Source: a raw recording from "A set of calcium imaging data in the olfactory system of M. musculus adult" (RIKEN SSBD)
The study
In vivo two-photon GCaMP imaging of sensory neuron cell bodies, their axon terminals in glomeruli, and mitral/tufted cells. The collection was made to compare activity during nasal airflow (natural breathing, artificial sniffing or continuous flow) and during odors at several dilutions.

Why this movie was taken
It is one recording of many, of mitral/tufted cells (dendrites in glomeruli, inferred) expressing GCaMP3, brighter when calcium rises, in a living tracheotomized mouse. Odor: butyric acid 1:100 (inferred from the label) for 12 s; onset about 55 s, inferred from other trials of the series, not recorded. Artificial sniffing, one cycle per 0.6 s (inferred). Both panels show the same 370 x 24 µm strip. Top: gray fluorescence, fixed contrast. Bottom: dF/F against the mean of 48-53 s, blurred 4 µm: black no change, red +30%, yellow +80%, white +150% or more, blue -25%, cyan -50%. 275 frames, 0.102 s apart, each the mean of 3 scans, covering 48.0-75.8 s of 81 s. No motion or bleaching correction; detector offset not subtracted. No structure is labelled.

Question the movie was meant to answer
Does fluorescence in this strip change around the odor exposure or with the sniff cycle, and if so where, when and in which direction?

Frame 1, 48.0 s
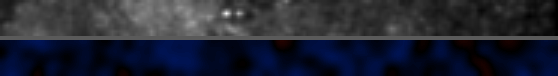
Mitral and tufted cells, the output neurons of the olfactory bulb, are being filmed here, probably where their apical dendrites branch inside glomeruli. In each glomerulus, axons of sensory neurons sharing one receptor release glutamate onto these dendrites, while periglomerular and other local interneurons restrain them. Firing and synaptic input raise dendritic calcium, which brightens GCaMP3; suppressed firing can lower it below rest. Sensory neurons are known to respond to airflow as well as odor, so each 0.6 s artificial sniff may impose a calcium rhythm even in clean air, though GCaMP3's slow decay would smooth it. Butyric acid, expected near 55 s, will test whether glomeruli are excited, inhibited or unaffected, and whether the odor changes any sniff-locked rhythm.

For now the dendrites are in their pre-odor state. Resting fluorescence is uneven, with a broad brighter territory that is probably dense glomerular neuropil and two small bright spots beside it that could be processes or a cell body. Most of the strip sits slightly below its own 48-53 s mean, with only faint, scattered patches above it. Such a widespread small dip could be the trough of a sniff cycle, but shared noise, slow drift or slight tissue movement would look the same in one frame.

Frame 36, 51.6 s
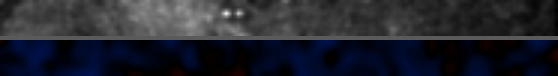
The mitral/tufted dendrites remain in their pre-odor state but already show a faint rhythm: GCaMP3 rises and falls about every 0.6 s across most of the strip, with crests near 48.3, 48.9, 49.4, 50.0, 50.6 and 51.2 s. The interval matches one artificial sniff. The swing is small, about 7% from trough to crest at the end beyond the bright territory, 5% in the dim neuropil on its other side and only 3% or so in the bright territory itself. Both the starting dip and the slight dip at 51.6 s fall in troughs, which supports the sniff-trough reading of the first moment.

Rhythmic clean airflow is known to entrain sensory neurons, partly through mechanosensation, and to lock bulb output neurons to the sniff even without odor (PMC7378796), so weak sniff-driven glutamate is a likely cause. The whole strip moves nearly in step, however, so a tiny depth movement or out-of-focus light in time with each sniff could add to it. The two bright spots shift along the strip by only about 0.1 µm with the rhythm, too little sideways motion to explain such broad swings.

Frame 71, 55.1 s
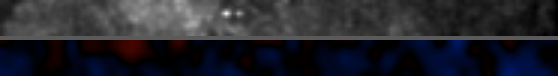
The mitral/tufted dendrites still show no odor response, although this interval reaches the inferred onset near 55 s. What continues is the faint 0.6 s ripple, with crests near 51.9, 52.5, 53.1, 53.7, 54.3 and 54.9 s, clearest in the neuropil at the end beyond the brightest territory, which rises about 5-7% at 52.5, 53.7 and 54.3 s. The dim regions on both sides of the brightest territory rise nearly together, as expected if each clean-air sniff gives their sensory neurons a weak common push; a small sniff-linked depth movement would look similar.

The brightest territory adds a slower swell of its own, about 8% at 52.9-53.0 s, while the other regions barely move. That local change could be spontaneous activity in one glomerulus, but it is brief and no larger than the ripple elsewhere.

At 55.1 s all regions are back at or a few percent below baseline, the trough due after the 54.9 s crest, so nothing yet signals excitation. Odor must still reach the epithelium and activate receptors, and GCaMP3 adds delay.

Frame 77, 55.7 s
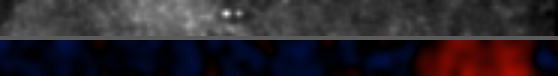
Mitral/tufted dendrites in one compartment now appear to be excited, the first change clearly above the clean-air ripple. The dim neuropil toward the far end stays near baseline through 55.6 s, then rises by about 13% within one 0.1 s step across about 65 µm, with fairly sharp sides. That width fits a slice through one glomerulus (median effective diameter near 78 µm in adult mice, PMC12686850), and the simultaneous rise fits dendrites sharing sensory glutamate and electrical coupling. The likely cause is the first sniff carrying butyric acid to receptors whose axons converge there, about 0.7 s after the inferred onset, although a spontaneous or airflow-driven burst remains possible until the rise persists or repeats.

The brightest territory stays at or slightly below baseline, so resting brightness, which also reflects GCaMP3 level and dendrite density, did not predict which dendrites responded. This supports separate inputs to the two regions. The two bright spots hold position, making tissue movement an unlikely cause; a brief rise at one of them at 55.5 s is gone by the next frame and is not an event.

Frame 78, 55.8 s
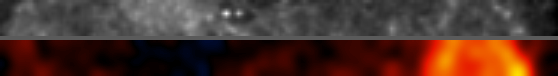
The mitral/tufted dendrites of the responding compartment are still accumulating calcium. Within one more 0.1 s step, GCaMP3 there climbs from about 13% to about 45% above baseline, reaching about 75% at the far lower edge. Growth over consecutive frames argues against a noise flicker. Because GCaMP3 lags calcium, this rise probably integrates a burst of sensory glutamate and dendritic firing that began slightly earlier. Odor remains the likeliest trigger, but one continuous rise cannot yet exclude a spontaneous burst.

The active zone keeps nearly the same borders, about 65 µm apart, as expected if the excited dendrites are confined to one glomerulus. Its rim rises by 50-60% and its lower middle by 35-45%, and small bright patches emerge along the rim in the raw fluorescence, perhaps individual dendritic tufts with stronger input or less unresponsive background.

The neighbouring neuropil and the opposite end edge up to 7-8%. That is no more than a clean-air crest, but it comes when their ripple should be near its trough, so it may be the first sign of excitation there. The brightest territory stays at baseline. Lateral inhibition is not visible.

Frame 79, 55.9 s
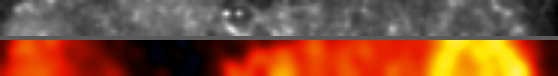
Mitral/tufted dendrites in several compartments are now excited, so the response is no longer confined to the one I described. Within 0.1 s, GCaMP3 rises from below 10% to roughly 35-40% across about 130 µm of neuropil beside the first responder, and similarly over about 40 µm at the opposite end. The first compartment climbs to about 85-100% along its rim and stays near 60-65% in its middle.

The brightest territory, lying between the newly active regions, stays near baseline. This sparing argues against a global brightness change and against excitation simply spreading along the strip. More likely, several glomeruli receive odor-driven sensory glutamate, the later ones following the first by about 0.1 s, within the same sniff; the broad neighbour is wide enough to hold more than one glomerulus. Weaker receptor activation or extra local relays could explain the lag. In other work, odor onset latencies depend on the glomerulus and spread over about 150 ms (PMC6397951). The quiet territory's receptor may be insensitive to butyric acid, or interneurons may hold its dendrites back. Such coordinated recruitment makes odor likelier than a local spontaneous burst.

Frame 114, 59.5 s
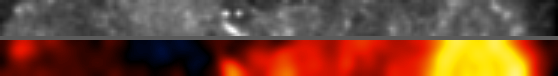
The mitral/tufted dendrites answer butyric acid with a train of calcium pulses, one about every 0.6 s, the rhythm of the artificial sniff. Crests come near 56.0, 56.6, 57.2, 57.8, 58.5 and 59.0 s. The second is the strongest, reaching about 110% above baseline in the first compartment, 100% in its broad neighbour and 80% at the opposite end, as if calcium from the first pulse had not cleared or the second sniff carried more odor. Between crests GCaMP3 falls by 20-45% of baseline fluorescence, so the near-baseline level at the opposite end around 58.2 s is a trough and not the end of its response. In each cycle the first compartment turns upward about one 0.1 s frame ahead of the others.

The crests also adapt, and at different rates: by 59.0 s they are about 95% in the first compartment, 55% in the neighbour and 35% at the opposite end. Sensory glutamate itself often adapts over successive inhalations of odor (PMC8059884), so weaker release is a likely cause; interneuron restraint could contribute.

The brightest territory rises briefly to about 20% at the strongest pulse, then ripples between baseline and about 10%, so its drive is weak but not absent.

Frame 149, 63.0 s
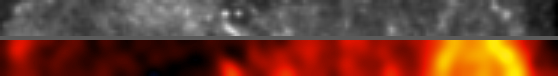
The mitral/tufted dendrites keep pulsing with every sniff while their response settles. From 59.6 to 62.6 s six more crests follow at 0.6 s intervals. The first compartment's crests decline slowly from about 90% to 78% and its troughs from about 58% to 49%. The broad neighbour swings between about 25% and 55-60%, ending near 46%. The opposite end does not decline further: its crests hold at about 40-50% and its troughs at 12-20%. Adaptation is thus mostly complete in the late regions and continues gently in the first, probably through slowly weakening sensory drive or growing interneuron restraint while odor still flows.

The first compartment still leads each cycle by about 0.1 s. At 63.0 s it has already turned upward again while the other regions are still falling to their trough.

Beside the two bright spots, a bright oblique process averages about 40-55% above baseline, perhaps a dendrite of a responding neuron, while the spots themselves rise only 10-15%. A small patch at the opposite end also stays higher than its surroundings. The brightest territory ripples between baseline and about 12%, always trailing the others.

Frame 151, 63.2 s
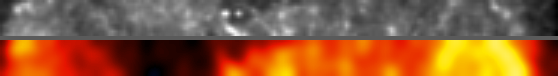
The mitral/tufted dendrites start another sniff pulse, in the same order as at odor onset. GCaMP3 in the first compartment leads, rising from about 50% at 62.9 s through 62% to nearly 80% above baseline by 63.1 s, then levels off. The broad neighbour, at its trough of about 20% at 63.0 s, barely changes in the next step and then climbs to about 45% by 63.2 s. The opposite end follows with it, from about 15% to 43% across some 70 µm, strongest at its small patch. Stronger receptor activation or faster recruitment probably puts the first compartment ahead again.

A fresh sniff delivering butyric acid is the likeliest cause, since this upstroke falls one 0.6 s cycle after the previous one. The fixed bright spots and the brightest territory, which is still near baseline, argue against movement or a global brightness change.

The opposite end's swing of almost 30% within 0.2 s shows how fully its dendrites recover between sniffs: calcium clears and GCaMP3 releases it quickly enough for each sniff to register separately.

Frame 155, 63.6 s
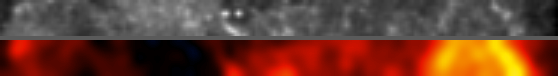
The mitral/tufted dendrites complete one calcium pulse, and the first compartment begins another. As calcium is cleared, GCaMP3 falls in all the responding regions, fastest from 63.3 to 63.5 s: the first compartment from about 70% to 48%, its broad neighbour from 46% to 25%. By 63.6 s the first compartment has turned back up to about 60%, while the neighbour keeps slipping to about 20% and the opposite end is down to about 15%, apart from its small persistent patch.

Successive upstrokes in the first compartment, at 63.0 and 63.6 s, are 0.6 s apart, exactly one artificial sniff. This supports sniff-locked bursts of sensory glutamate during odor, with that glomerulus recruited first again. Pauses in odor delivery, probably helped by interneuron feedback, would allow the dips. GCaMP3 can follow them: its calcium release half-time is about 0.13 s at body temperature (PMC4630588). The brightest territory swings only about 10% and crests later than the rest, so it carries weak drive or spill-over light, and a shared artifact cannot account for the large pulses.

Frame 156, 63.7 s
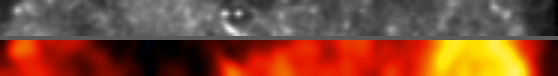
The mitral/tufted dendrites outside the first compartment now join the new pulse, one 0.1 s frame after it turned upward. GCaMP3 climbs in the broad neighbour from about 20% to 30% above baseline, and at the opposite end from about 15% to 28%, with its persistent patch near 45%. The first compartment is already near its crest, at about 78% on average and close to 100% along its rim, and its middle still trails.

The opposite end's upstrokes, at 63.1 and now 63.7 s, are 0.6 s apart, matching the artificial sniff and the earlier pulses of this odor period. The repeated lead of the first compartment fits a fixed latency for each glomerulus, probably set by how strongly butyric acid activates its receptor; slower local circuits could add to the lag.

The oblique process beside the fixed bright spots brightens with its neighbours, consistent with a dendrite sharing their drive. Most of the brightest territory stays near baseline, so this pulse is not simply a global brightness change.

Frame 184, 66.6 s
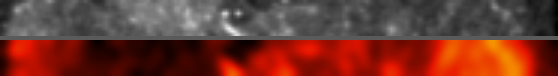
The mitral/tufted dendrites keep pulsing once per sniff, with little further adaptation. Crests in the first compartment near 63.8, 64.3, 65.0, 65.6 and 66.2 s reach 72-78% above baseline and fall to about 45-50% between. The broad neighbour and the opposite end crest about one 0.1 s frame later, at 45-55% and 40-50%, and fall to 15-25%. Each sniff therefore still delivers effective sensory glutamate after almost 11 s of odor, and each pause lets calcium clear. The lasting offset explains why the first compartment can be high while the others are low, as at 66.1 s, and the reverse near the end of a pulse.

The late regions reach just over 50% at 65.7 s, the opposite end's strongest crest since 57.2 s. The neighbour remains at about half its initial peak, so its early adaptation was real. The brightest territory ripples between baseline and about 13%, cresting after the others, consistent with weak receptor input or spill-over light.

By 66.6 s the first compartment is down to about 44% and the others to about 20%. This matches the troughs before it, so the drive has not yet clearly weakened.

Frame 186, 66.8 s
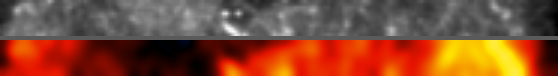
The mitral/tufted dendrites launch another sniff-timed pulse, so the low at 66.6 s was a trough, not the end of the response. GCaMP3 in the first compartment jumps from about 44% to 64% above baseline by 66.7 s, then gains more slowly to about 72%. Its broad neighbour and the opposite end stay low in that step, and climb only at 66.8 s, to about 30-35%.

The first compartment's upstroke comes five 0.6 s cycles after the one near 63.6 s, and its one-frame lead is unchanged. Sensory glutamate thus probably still arrives in phase with the artificial sniff, with glomerulus-specific latencies that survive 11 s of excitation. The pulse shows that effective drive remains near the inferred odor end, from continuing delivery or odorant lingering in the nose.

The brightest territory is at its own low, a few percent above baseline, as the others rise. Because it crests later in every cycle, this is what a delayed weak drive would give, and inhibition from active neighbours need not be invoked.

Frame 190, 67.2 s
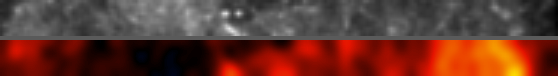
The mitral/tufted dendrites finish this sniff-timed pulse, and the first compartment leads on the way down as well as up. Its GCaMP3 already slips at 66.9 s, while the broad neighbour and the opposite end are still climbing to about 40-45%. All three then fall, fastest between 67.0 and 67.2 s, leaving the neighbour at about 20% and the opposite end at 10-20%. Sensory glutamate probably reaches and leaves the first glomerulus earlier in each sniff, with calcium clearance and perhaps interneuron feedback shaping the decline.

By 67.2 s the first compartment has stopped falling, at about 45%, and has begun to edge up. A next pulse would be due about now, but this gain is too small to call one. The fall resembles earlier troughs, so it does not yet mark odor offset.

The brightest territory rises to roughly 10% just after the others and sinks back, which fits faint shared drive or out-of-focus signal and gives no sign that active neighbours inhibit it.

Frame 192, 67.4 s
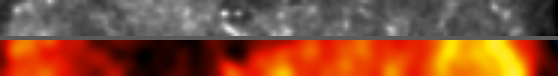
The mitral/tufted dendrites fire up for yet another sniff-timed pulse, so the low at 67.2 s was again a trough rather than the end of the response. GCaMP3 in the first compartment jumps from about 45% to 65% above baseline by 67.3 s, its middle still trailing its rim, then gains little. The broad neighbour and opposite end rise only slightly in that step, then climb at 67.4 s to roughly 40%, so the one-frame lead holds.

These upstrokes follow those of 66.7-66.8 s by 0.6 s, one artificial sniff, which strengthens sniff-locking. The pulse falls just after the inferred odor end near 67 s, but excitation began about 0.7 s after the inferred onset, so a similar lag at offset would allow it. Lingering odorant could also sustain it, as could an error in the inferred timing. Clean airflow alone is less likely, since the ripple it left before odor was several times smaller and reached all regions nearly together, without this lead.

Most of the brightest territory stays near baseline, arguing against a shared artifact.

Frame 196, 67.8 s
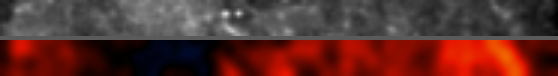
The mitral/tufted dendrites finish another sniff-timed pulse and fall into a deeper trough than before, possibly the first sign that odor drive is weakening. At 67.5 s GCaMP3 in the first compartment is already slipping, while the broad neighbour and the opposite end edge up to their peak near 45%. All three then decline together through 67.8 s, the neighbour to about 17% and the opposite end to about 15% above baseline.

The first compartment reaches about 32%, with its rim near 45%, below the 43-44% average of the two previous troughs. Less sensory glutamate per sniff would let calcium clearance pull GCaMP3 lower, as expected soon after odor offset. However, the next upstroke is due only around 67.9 s, so no pulse has yet been missed.

The brightest territory also drifts down to about baseline, the usual end of its own small swing, so the deeper trough in the first compartment is unlikely to be a shared dimming.

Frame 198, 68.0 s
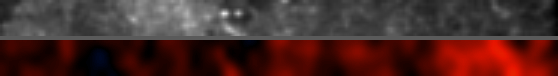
The mitral/tufted dendrites miss the pulse that was due, the best sign so far that odor drive has ended. At the 0.6 s rhythm, the first compartment should have turned upward near 67.9 s and the others by 68.0 s. Instead GCaMP3 keeps falling: the first compartment to about 20-30% above baseline, its broad neighbour to roughly 10-15%, and the opposite end nearly to baseline, where even its persistent patch fades.

With the previous upstroke at 67.3 s, drive lasted from about 55.7 s to before 67.9 s, which fits a 12 s odor that reached the glomeruli with a short lag. Sensory glutamate has probably dropped, leaving calcium clearance and GCaMP3 decay to carry the signal down; the first compartment remains highest because it started highest. One missed pulse could still be a delayed or weak sniff.

The brightest territory recovers from slightly below to slightly above baseline while the others fall, so a shared dimming or depth shift is not the cause.

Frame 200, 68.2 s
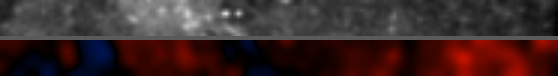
The mitral/tufted dendrites go on relaxing with no new pulse, which strengthens the reading that odor drive has stopped. The neighbour and opposite end should be peaking around 68.1 s; instead GCaMP3 slips to within a few percent of baseline in most of the neighbour, and to about baseline in much of the opposite end. The first compartment, now about 0.3 s overdue, sinks from 20-30% to roughly 10-20% above baseline, and the oblique process loses most of its signal. A merely late sniff is therefore less likely. The fall is also slowing, as expected when calcium clearance and GCaMP3 decay approach rest without fresh sensory glutamate.

The neuropil between the opposite end and the brightest territory dips about 4%. Interneuron inhibition outlasting the odor could do this, but so could flicker or a small depth shift. The brightest territory is slightly raised, by 8-10%, about as much as its swell before odor, so neither change counts as a response.

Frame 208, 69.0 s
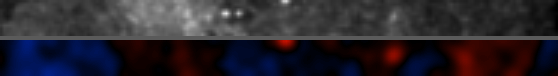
The mitral/tufted dendrites at the opposite end now fall below their pre-odor level, while the other responders settle close to rest. From 68.5 s GCaMP3 there stays down about 5-8%, locally 10%, across roughly 70 µm, nearly the zone that pulsed during odor. The dip seen at 68.2 s beside it thus looks less like flicker. Sensory glutamate falling below its resting, airflow-driven level, interneuron inhibition outlasting the odor, or slow afterhyperpolarization could each silence resting activity and let calcium fall. The brightest territory stays slightly above baseline, arguing against uniform bleaching or dimming.

A local depth shift remains possible, because a small bright structure at the strip's edge, perhaps a process or cell body, stands out at about 15-20% above baseline. Its own calcium could also be slow to clear.

The first compartment slips to roughly 5-10% above baseline, its broad neighbour to about baseline. No region fires an odor-sized pulse around 68.5 s, so two sniffs have now passed without clear excitation. Only a swing of a few percent remains in the neighbour, the size of its clean-air ripple before odor.

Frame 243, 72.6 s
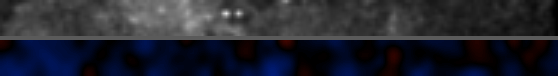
The mitral/tufted dendrites finish returning to rest after the odor, with no renewed excitation. GCaMP3 in the first compartment fades from about 5% above baseline to baseline by 70.3 s, completing calcium clearance. A short process between it and its broad neighbour stays about 10-15% above baseline through 70.9 s, then loses most of that signal, so its calcium may clear more slowly. The neighbour stays near rest.

The faint 0.6 s ripple of the pre-odor period is back. The broad neighbour, for example, crests near 69.2, 69.8, 70.4 and 71.0 s by about 4%, and the first compartment no longer leads as it did under odor. Clean-air sniffs therefore probably still give the dendrites a weak push, although sniff-linked depth movement could contribute.

The opposite end averages about 6% below baseline until about 70 s and then some 3-5% below, rippling with the sniff, while the brightest territory is raised a few percent until about 71 s. A dip of several seconds in odor-responsive neuropil fits reduced resting drive, lingering inhibition or afterhyperpolarization, though a local depth shift remains possible. The slight dips across much of the strip near 72.0 and 72.6 s are ripple troughs, not drift.

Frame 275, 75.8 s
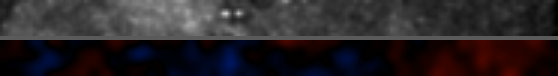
The mitral/tufted dendrites stay near rest, and the lingering dip at the opposite end gradually lifts. Averaged over each sniff, GCaMP3 there is still about 4-5% low at 73.4 s and about 3% low at 74.0 s, then within about 2% of baseline from 74.6 s onward. A dip of roughly 5-6 s that recovers argues against simple bleaching. Returning resting drive, or waning interneuron inhibition or afterhyperpolarization, could explain it, though reversal of a small depth shift could too.

The clean-air ripple continues, with crests near 72.9, 73.5, 74.2, 74.7 and 75.3 s. All regions rise by a few percent together, the brightest territory by up to about 9%, then fall back, so the broad brightening around 74.2 and 75.3 s is two crests of the sniff rhythm and not new odor excitation or slow drift.

By 75.8 s the first compartment stands about 6% above baseline. Its sniff average has crept up from near zero to about 4% since 72 s, far below its odor pulses, so weak spontaneous or airflow drive or slight drift is enough to explain it.

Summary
Mitral and tufted cells gather sensory glutamate through dendrites in glomeruli, and their GCaMP3 reports the resulting calcium. Before odor, the dendrites showed only a faint 0.6 s ripple, 3-7% from trough to crest, nearly in step along the strip. At 55.7 s one compartment, about 65 µm wide and probably a glomerulus, became excited; its broad neighbour and the neuropil at the opposite end followed about 0.1 s later. Twenty pulses came, one per 0.6 s, to 67.5 s, probably as each sniff renewed sensory input. The second was the strongest (56.6 s: about 110% in the first compartment, 100% in the neighbour, 80% at the opposite end). Crests then adapted to about 70%, 45% and 40%, most within 3-4 s in the late regions and slowly in the first. The brightest territory, lying between responding regions, reached about 20% once and otherwise averaged near 5%. The pulse due at 67.9 s failed, and signals fell to rest as calcium cleared. The opposite end then dipped about 5-8% below baseline, recovering by about 74.5 s, while the faint ripple continued.

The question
Fluorescence changes both around the odor and with the sniff cycle. Three regions brighten from 55.7-55.9 s, pulse for about 12 s and decay after 67.5 s. The pulse period is 0.60 s, with amplitudes of about 15% around the mean in all three. The same period appears in clean air before and after odor, at roughly 2-4% amplitude, so the odor enlarges an existing rhythm about four- to eightfold and changes its order: the first compartment leads by about 0.09 s during odor but not before it. Three sister trials show the same responders, rhythm and lead. Sniff-locking is still inferred, because neither sniff nor odor timing was recorded. The clean-air ripple could include sniff-linked depth movement; sideways movement, about 0.1 µm at that rhythm, is too small.

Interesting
First, the first compartment leads at onset and in every odor pulse by about 0.09 s, yet in clean air it and its neighbour move together. Odor therefore seems to advance its phase within the sniff. Onset latencies are known to depend on the glomerulus (PMC6397951), so such a shift could help to encode odor identity. I am confident of the order and the shift, since they repeat across trials. Faster scans with a recorded sniff, across dilutions, would test whether stronger odor advances it further.

Second, the brightest territory responds only weakly between excited neighbours, and its small pulses trail the first compartment by about 0.16 s. Its receptor may be nearly insensitive to butyric acid, interneurons may hold its dendrites back, or the signal may be out-of-focus light. Other odors, imaging of its sensory axon terminals and local GABA receptor block would separate these.

Third, the opposite end stays slightly below baseline for about 6 s after odor. A dip there also follows odor in the sister trials, weaker in one of them, so it is not chance flicker, but a repeatable depth shift could mimic it. Earlier dual imaging found that suppressed calcium in these cells nearly always came with suppressed glutamate input (PMC8059884), so reduced resting sensory drive deserves testing beside lingering inhibition. A calcium-insensitive reference fluorophore, a glutamate sensor and GABA receptor block would decide.

